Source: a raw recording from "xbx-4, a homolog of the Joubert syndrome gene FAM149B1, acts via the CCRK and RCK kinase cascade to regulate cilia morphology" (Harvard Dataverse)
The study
The authors study XBX-4, the worm homolog of the Joubert syndrome protein FAM149B1, in sensory cilia of live C. elegans. The deposit holds GFP time-lapses of AWA, amphid and phasmid cilia in wild type and in dyf-18 mutants (DYF-18 is the worm CCRK kinase).

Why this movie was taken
It is one of several wild-type AWA recordings made to examine XBX-4::GFP by kymograph. All recordings were deposited, including ones filed as not moving or discarded, so particle movement should not be assumed. It shows the head at the cilia of the AWA olfactory neuron. Grey is XBX-4::GFP, from a gpa-4-derived AWA promoter (inferred from the file name); dendrites and autofluorescence may also appear. Single plane, 488 nm, 512 x 512 px, 0.133 µm per pixel, 239 frames about 0.301 s apart (0 to 71.6 s). No stimulus is recorded; age, immobilisation and orientation are unknown. Smoothed, fixed contrast, gamma 0.54, no bleach correction; the brightest spots may clip. Probably motion-aligned before deposit, so shifting black edges and whole-image jumps or rotations can be artefacts.

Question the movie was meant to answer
Where is XBX-4::GFP in wild-type AWA cilia, and does any of the signal move along them, and if so in which direction and how fast?

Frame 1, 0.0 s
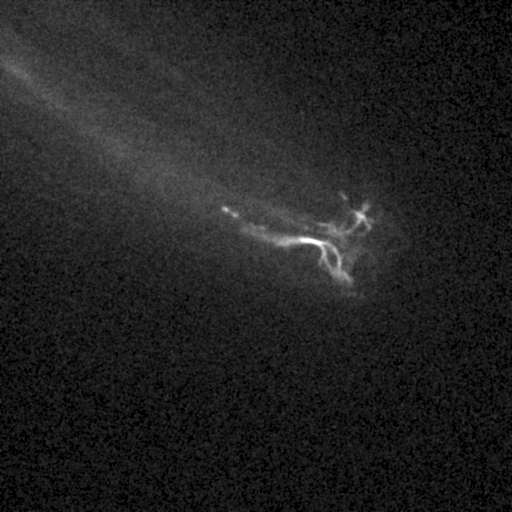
The AWA olfactory neurons are a left-right pair that each send a dendrite to the nose, where it ends in a branched cilium embedded in the amphid sheath glia. From other work, odorant receptors such as ODR-10, which detects diacetyl, reside in this ciliary membrane, and the branching probably enlarges the sensing surface. Kinesin-2 motors carry IFT trains and cargo outward from the ciliary base along microtubules, and dynein returns them. The experiment asks whether XBX-4, the FAM149B1 homolog, rides this traffic or stays put; related work places CCRK-family kinases such as DYF-18 in the control of cilium length and IFT.

At the start, XBX-4::GFP is already well inside the cilia. It is most concentrated in one short stretch, probably the proximal ciliary stalk, and continues into at least two thin branches that meet or overlap distally. Behind the stalk lies a broader, dimmer zone, probably the periciliary dendrite ending, with two puncta farther back that could be dendritic cargo. A second branched structure nearby is probably the partner AWA cilium, although a single plane cannot exclude branches of the same one. The near-continuous filling could mean freely diffusing, membrane- or axoneme-associated, or closely spaced transported protein, and one frame cannot show movement.

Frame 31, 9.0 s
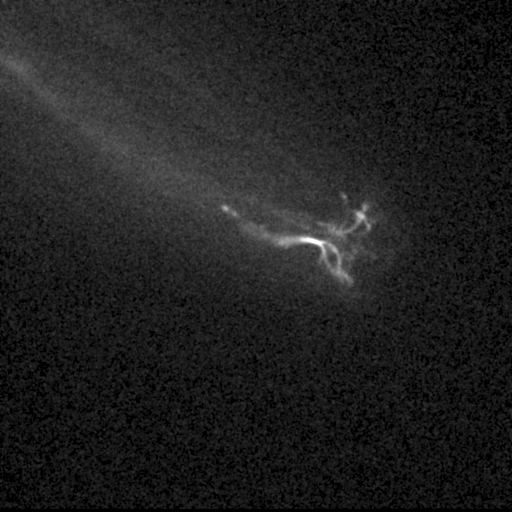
The AWA cilia hold XBX-4::GFP in a steady distribution over these 9 s. The proximal stalk remains the most concentrated stretch, both branches beyond it stay filled, and the partner structure keeps its bright node and side branches. In AWA, IFT particles are visible almost only in the primary stalk and very rarely in the thin branches (PMC11593760), so the stalk is the place to look for movement. At the 0.5 to 1 µm/s typical of worm IFT, a train would cross its roughly 3 µm within several seconds. Faint brightness fluctuations along the stalk do lean toward the tip, including one weak streak at about 7.5 to 9.3 s that advances at roughly 0.7 µm/s. So short a stretch cannot establish transport, and most of the protein does not visibly move. No discrete particle can be followed along a branch.

The two puncta behind the cilium stay in place, which weakens the idea that they are moving dendritic cargo; docked vesicles or a local accumulation in the dendrite fit better. Both are dimmer, by about 15 and 25%, as are the dendrite ending and the far tip of the main loop. The stalk and tissue background lose only about 4%, so these parts are probably leaving focus rather than losing XBX-4.

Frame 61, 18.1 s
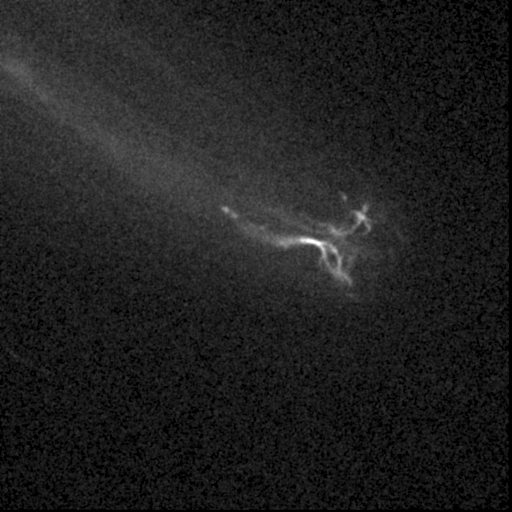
The AWA cilia still hold XBX-4::GFP in the same compartments after 18 s, and this pattern argues against simple volume filling. A freely diffusing protein should look brightest where the neurite is thickest in focus, yet the narrow proximal stalk is about three times as bright as the broader dendrite ending behind it. The cilium therefore probably concentrates XBX-4 there, by binding to the axoneme or membrane or by repeated IFT delivery, although overlapping branches or the stalk's focal position could exaggerate the contrast.

Within the stalk, weak fluctuations again travel more toward the tip than toward the dendrite, as they would if a small fraction of XBX-4 rode anterograde IFT. They remain too faint to follow as separate particles, and no patch can be followed along the unevenly filled branches.

The puncta, dendrite ending and far tip have lost roughly a quarter to two fifths of their starting brightness, while the background has lost under a tenth and one branch of the main loop hardly anything. Such uneven fading fits a slow focus shift plus bleaching better than redistribution of the protein. Both puncta remain in place; vesicles in worm dendrites can travel about 1 µm/s, so these are probably docked or retained.

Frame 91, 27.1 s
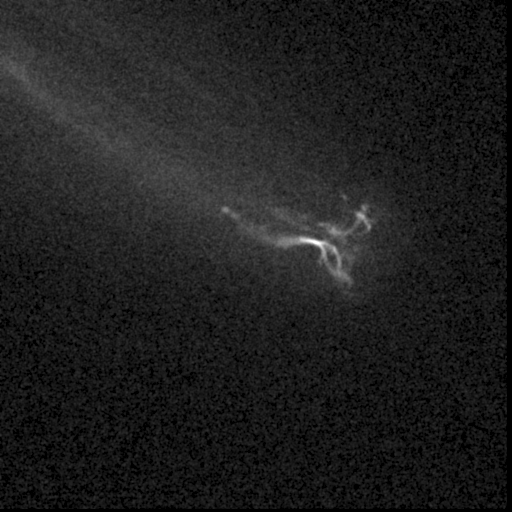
The AWA cilium continues to send a small part of its stalk XBX-4::GFP toward the tip while the bulk stays where it was. One of the clearest faint streaks so far runs tipward along the stalk from about 23 to 25 s, covering some 1.4 µm at about 0.7 µm/s, a pace consistent with kinesin-2-driven IFT. The signal is only a few percent above its surroundings, so I read it as probable anterograde transport rather than a tracked particle. The main branches remain continuously filled and show no comparable movement.

A broad, dim process runs up to the base of the partner structure from the dendrite side, parallel to the first dendrite ending. It has been there from the start and is fainter now than at 0 s, but its course supports two AWA endings rather than branches of one. The partner shows no equally concentrated stalk, so that enrichment is either out of focus there or partly due to how the first cilium lies in the plane.

The partner's node, both dendrite regions and the puncta have all dimmed further, by much more than the background, again suggesting focus drift with bleaching. Both puncta stay put, the distal one fainter, consistent with retained material.

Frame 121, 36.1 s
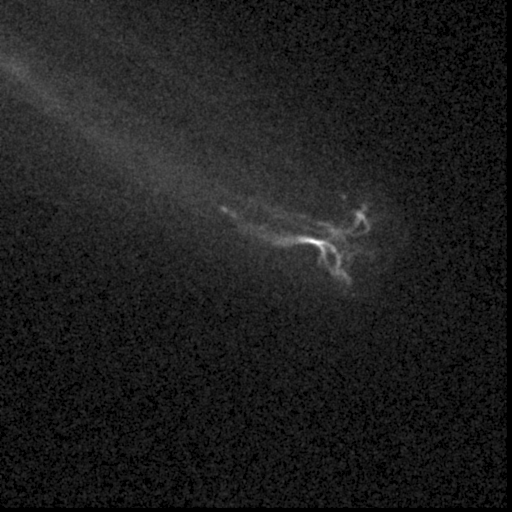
The AWA cilia keep XBX-4::GFP in the same compartments through 36 s, while the dendrite side slips steadily out of focus. The puncta, dendrite ending and far tip of the main loop have fallen to about half their starting brightness, against a background loss of about one sixth, so bleaching alone cannot explain it. The process beside the main loop is about as clear as at 27 s, but a faint arc reaching farther outward from it is visible again, as it was at 9 s. Bleaching cannot reverse like this, so the arc's fading was mostly focus drift, or a slight movement of the nose, rather than loss of protein or branch retraction.

In the partner structure, the arms below the node outline a small, nearly closed loop that has been present since the start, which suggests branching or crossing of branches in projection, as in the first cilium.

The proximal stalk remains the most concentrated stretch and the two puncta stay put. The beads along the main branches are stationary. In the stalk, by contrast, the faint fluctuations lean clearly toward the tip, strengthening the case that a small part of XBX-4 moves by anterograde IFT.

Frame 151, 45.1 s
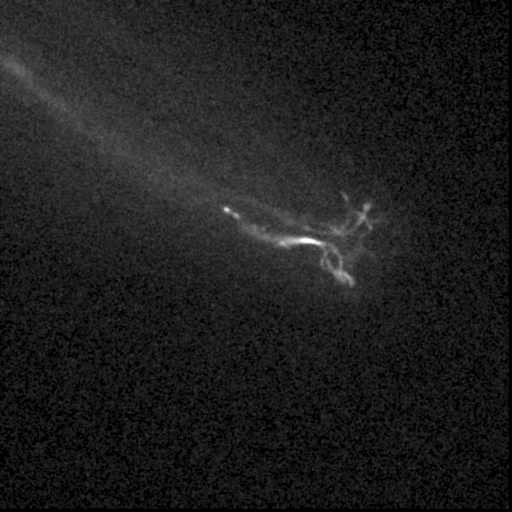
The AWA cilia have probably shifted by a fraction of a micrometre through the focal plane, as happens when the nose of a living worm twitches. Between about 37.9 and 39.7 s the puncta and the far tip of the loop more than double in brightness, ending above their level at 0 s, and the dendrite ending and its bulge brighten too. In the same step both main branches dim, a side strand of the loop sharpens, and the partner's loop opens as its lower arc drops out of view and another arm appears. All of this largely holds to 45 s. Such simultaneous, opposite changes in separate compartments fit movement of the tissue better than protein transport or branch growth. The brightest part of the stalk also moves about 1 µm toward the dendrite, but in the same step, so I would not call it retrograde IFT.

The shift is informative: the stalk stays the most concentrated stretch at a new focal level, making real XBX-4 enrichment there more likely. The puncta are now strong and still in place, so their earlier fading was mainly focus, and retained material remains the best guess. The partner's arms now cross openly, so its small closed loop at 36 s was probably a projection of overlapping branches.

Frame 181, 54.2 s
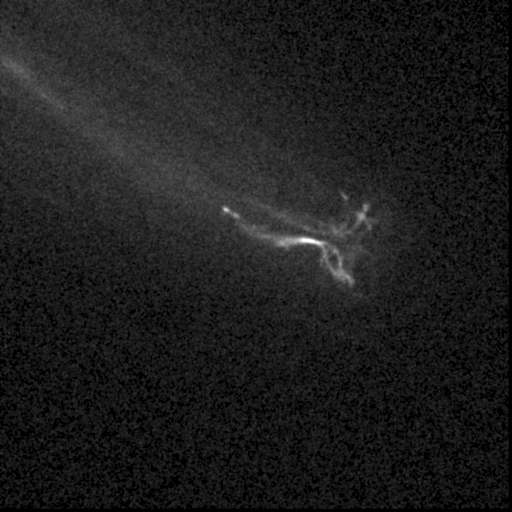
The AWA cilia keep XBX-4::GFP in the same compartments through 54 s, with the proximal stalk still the most concentrated stretch. The tissue is easing back from its shift near 39 s: the puncta and the far tip of the loop dim by about 15 to 20% and the stalk's dendrite-side edge moves part of the way back, while the partner's node and both main branches hold their brightness. Opposing trends like these fit slow focus recovery plus bleaching rather than branch loss or protein leaving the cilium. The side strand of the main loop is only slightly fainter. One short partner segment stands apart from the node, as it has since the start. A living cilium is continuous, so if it belongs to the partner, the faint link probably lies out of focus or holds little XBX-4.

Both puncta are dimmer but have not moved. A vesicle travelling steadily at about 1 µm/s would have covered some 50 µm by now, so retention is well supported, though what holds them is unknown. I can follow no patch along a branch. Weak tipward movement is still present in the stalk, less marked than before the shift, so IFT of a small XBX-4 fraction probably continues alongside the retained pool.

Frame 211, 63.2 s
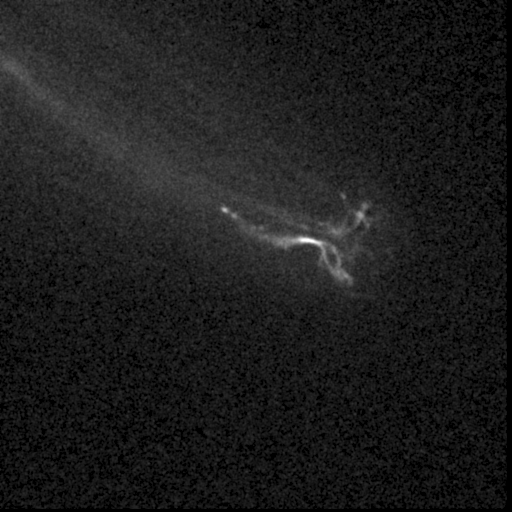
The AWA cilia still hold XBX-4::GFP in a stable pattern at 63 s, with the proximal stalk the most concentrated stretch and the two-stranded loop filled beyond it. The stalk pool has now lasted far longer than the several seconds an IFT train would need to cross it, so it is either bound there or continually replaced. Faint streaks run tipward along the stalk again, most clearly around 58 to 61 s at roughly 0.6 µm/s. Some XBX-4 therefore probably enters with anterograde IFT, but these images cannot show how much of the pool turns over.

The partner's isolated segment keeps nearly the same length, about 0.9 to 1 µm, and only fades slightly. A very faint line beyond the tip of the main loop, seen in the first seconds, is visible again. With the loop's far tip fading while this line returns and a partner arm clears, the tissue is drifting back toward its earlier focal level; branch shrinkage or growth is unlikely.

The dendrite ending looks blurrier, but I cannot trace any patch leaving the puncta. Both puncta are dimmer and shift only slightly, in step with the partner's node, so they remain retained rather than transported.

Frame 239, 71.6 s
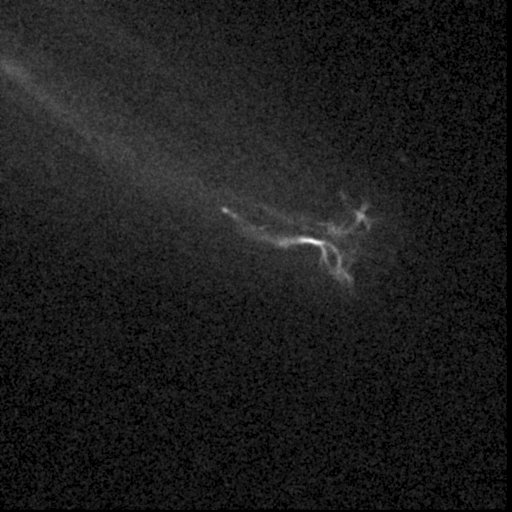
The AWA cilia finish the recording with XBX-4::GFP in the compartments where it began: most concentrated in the proximal stalk, present through the branches, and in a dimmer dendrite ending with two puncta behind it. The tissue has nearly returned to its earlier focal level. The stalk's peak is back toward the tip side, one strand of the main loop and several partner arms become clearer although bleaching continues, and the puncta, dendrite ending and partner's isolated segment fade. The faint line beyond the main loop persists to about 66 s and then weakens, too faint to read as ciliary retraction.

The puncta remain in place, the distal one dimmer. Over 71.6 s no movement is detectable in the branches or dendrite, but in the stalk the weak fluctuations travel toward the tip more than toward the dendrite both before and after the shift, at about 0.6 to 0.7 µm/s. That matches anterograde IFT, and each moving packet probably carries about 5 to 10% of the local brightness. A mostly retained or slowly exchanged pool with a small IFT-borne fraction therefore fits best. Inward return is not detected, but weak retrograde movement would be missed here. Photobleaching the stalk would test how much of the pool is resupplied.

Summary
AWA olfactory neurons sense odours through branched cilia at the nose; kinesin-2 and dynein run IFT along their microtubules, in AWA almost only detectably in the unbranched stalk (PMC11593760). Here XBX-4::GFP already fills the cilium at 0 s and keeps essentially the same distribution to 71.6 s. It is most concentrated in a proximal stalk of about 3 µm, continues into thin branches, and is dimmer in the presumed periciliary dendrite behind. Two puncta lie farther back, and a second branched structure is probably the partner AWA cilium.

Most visible change came from focus. From 0 to 37 s the puncta, dendrite ending and far tip slowly faded to about half, far more than the background. Between about 37.9 and 39.7 s they rebounded, the puncta and tip to above their starting level, as the main branches dimmed, and the tissue then drifted back until 71.6 s. Such linked, opposite and partly reversible changes fit nose movement or focus drift, with some bleaching, rather than branch growth, loss or protein redistribution. Beneath them, weak tipward movement ran through the stalk.

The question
The movie shows location well: XBX-4::GFP occupies the stalk, branches and dendrite ending throughout, with stalk enrichment persisting through focus changes. Overlap or orientation could still exaggerate that enrichment.

It also gives probable evidence of movement in the stalk. Brightness fluctuations there travel toward the tip at about 0.65 µm/s before the shift and 0.6 µm/s after it, well beyond what chance would give, with occasional faint streaks such as the one at 23 to 25 s. This fits anterograde IFT of a small fraction, with each packet about 5 to 10% of local brightness. The lasting stalk pool is bound or continually replaced. No comparable movement appears in the branches or dendrite, where a regular series of packets of about 10% would probably have shown. Inward movement is not detected but not excluded, because the stalk partly saturates and weak retrograde traffic would be missed. The result rests on one cilium; three other wild-type AWA recordings examined the same way showed no consistent direction, so it needs replication.

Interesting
1. The two puncta lie roughly 11 to 12 µm behind the stalk, about 1.6 µm apart, and stay there throughout. They could be docked vesicles, a local dendritic swelling, aggregates of overexpressed protein, or material taken up by the sheath glia, which can receive vesicles shed by AWA (PMC8492061). I am confident they are retained, not what they are. Endosome, membrane and glial markers, and endogenously tagged XBX-4, could separate these.

2. The partner structure shows no equally concentrated stalk. This may be orientation or focus, and less likely a real left-right difference; confidence in a biological difference is low. Z-stacks of both AWA cilia, with a co-expressed membrane marker for normalisation, would test it.

3. The dendrite ending has a small bulge just behind the stalk, brightest at 0 s and from about 39 to 45 s. It could be the periciliary membrane compartment, a vesicle-containing bulge at the base of worm cilia (PMC3965213), or an overlapping process. My confidence is moderate that the bulge is real, low for its identity. Transition-zone and periciliary markers would place it, and photobleaching the stalk would show whether XBX-4 is resupplied from there; the receptor ODR-10 recovers about a third of its AWA cilium signal in 40 s (PMC11593760).

